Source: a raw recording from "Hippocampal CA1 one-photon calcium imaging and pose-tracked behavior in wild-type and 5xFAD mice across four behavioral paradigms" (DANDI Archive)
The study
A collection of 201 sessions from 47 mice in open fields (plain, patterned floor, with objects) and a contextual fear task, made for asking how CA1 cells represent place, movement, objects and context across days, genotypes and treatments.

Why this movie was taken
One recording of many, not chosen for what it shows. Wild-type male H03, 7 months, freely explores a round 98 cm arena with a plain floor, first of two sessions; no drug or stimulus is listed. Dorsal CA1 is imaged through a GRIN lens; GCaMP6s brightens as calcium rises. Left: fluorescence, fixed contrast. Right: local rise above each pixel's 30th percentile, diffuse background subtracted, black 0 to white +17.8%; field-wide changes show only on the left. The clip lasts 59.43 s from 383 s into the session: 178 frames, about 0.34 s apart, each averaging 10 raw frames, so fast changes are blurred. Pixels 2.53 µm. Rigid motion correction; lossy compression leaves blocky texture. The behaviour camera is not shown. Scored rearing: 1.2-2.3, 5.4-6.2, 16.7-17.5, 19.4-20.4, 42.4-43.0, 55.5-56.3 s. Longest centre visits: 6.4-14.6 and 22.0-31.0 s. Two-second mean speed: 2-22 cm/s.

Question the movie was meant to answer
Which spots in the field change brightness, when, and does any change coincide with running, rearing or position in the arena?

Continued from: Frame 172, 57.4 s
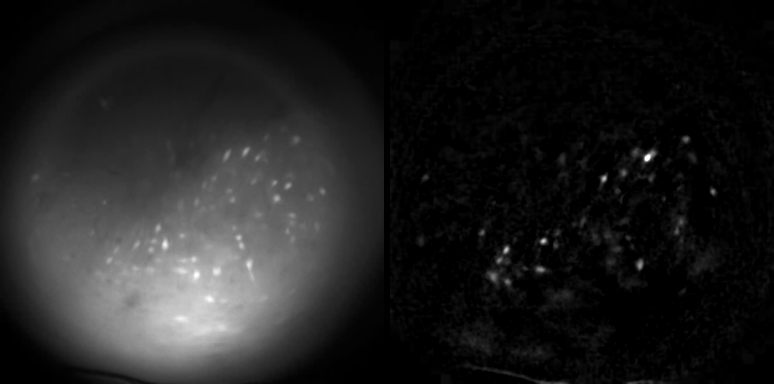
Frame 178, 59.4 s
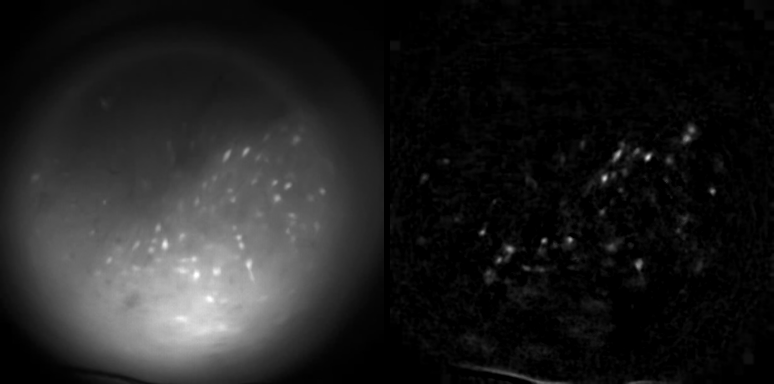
CA1 activity jumps to the band's lower end and then spreads in the upper band, more than a second after the last rear. An outer lower-end cell is weak at 57.4 s and very bright by 57.8 s, with a streak running from it. The streak falls to about a quarter of its peak by 58.4 s while the soma still keeps about two-thirds, and the soma then reaches about a third by 59.4 s. This again fits a short burst with faster clearance in a dendrite. By 58.4 s a source farther out appears, and the upper lobe of the two-lobed source brightens and widens, suggesting renewed firing or a neighbour joining.

In the upper band, the cell active around the rear recovers slowly. Another, where a cell has fired several times before, peaks near 58.1–58.4 s, and an elongated cell between them rises from 58.8 s. The field's edge shifts by 59.4 s, so the weakest late signals are uncertain.

No rear is scored and the mouse enters the centre only at 58.6 s, after the first of these onsets. Their stagger leaves finer place, heading or speed as possible drivers; testing them needs the tracked position and repeated visits.

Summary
CA1 pyramidal cells integrate CA3 and entorhinal input, and in other work many fire in particular places. Here, small, changing sets of cells, probably pyramidal, showed calcium transients, with most of the field near baseline at any moment. Activity began in the band (0.0 s) and passed through nearby groups to about 8 s. During the first centre visit one upper-band cell fired strongly (peak near 11 s) and others joined from 12.4 s; middle and lower-band cells took over around 16–18 s. The second visit brought turnover from lower-end to mid-band cells (24.8–25.5 s) and then outward. The largest lower-band transients began at 31.9 and 40.3 s; each took about 10 s to clear. Upper-band (44.3, 56.1 s), mid-band (47.0 s) and lower-end (57.8 s) cells fired later. Onsets were often abrupt and decay took seconds, as GCaMP6s clearance predicts. After motion correction the image moved by less than about 0.4 µm, and neighbours often changed in opposite directions, so tissue movement cannot explain the main events.

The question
Partly answered. The movie shows clearly which spots change and when: compare 0.0, 16.8, 30.9, 45.3 and 59.4 s. Rearing: 4 of 50 strong onsets fell within the six rears, against about 4 expected by chance, and I identified no cell that responded to every rear. Two neighbouring upper-band cells are the best candidates, one active at 17.1 and 55.4 s, the other at 43.0 and 56.1 s. Running: two-second bins at 16 cm/s or more held 3.2 strong onsets each, against 1.4 in slower bins, with the largest group at 40–42 s. This is suggestive only (about a 7% chance when the record is shifted in time), and the same mouse's later clip on a patterned floor shows no such relation. Position: cells turned over within both centre visits, and overall activity was no higher in the centre than by the wall. Exact position cannot be tested, because no track is shown.

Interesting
First, the two most prolonged-looking bursts were mainly large ones. The lower-band soma that fired at 40.3 s looked saturated for over 10 s, but its raw fluorescence peaked by about 42.5 s and then halved about every 3 s. Smaller bursts halved in 1–2 s. Indicator or calcium clearance that slows after a large load, or firing that tapers as the mouse leaves a place field, could explain the difference. I am confident of the time course, not the cause. Faster sampling with spike inference would test it.

Second, streaks beside active somata repeatedly faded first (32.9–34.6, 43.6–45.0, 57.8–58.8 s), even when each is scaled to its own peak, so this is not just dimness. They may be dendrites invaded by backpropagating spikes; in mouse cortex GCaMP6s signals are also slower in somata than in dendrites [PMC6974354]. Confidence is moderate, since overlapping neurites remain possible. Two-photon imaging of sparsely labelled cells would test it.

Third, a spot at the same place in the upper band fired at 0.0, 12.4, 44.3, 53.1 and 57.4 s. It is probably one cell reactivated repeatedly, though a close neighbour is possible. One onset came in the centre and the others by the wall, so a single central place field would not explain it. Demixed traces compared with position in both sessions would show whether its transients share a location.

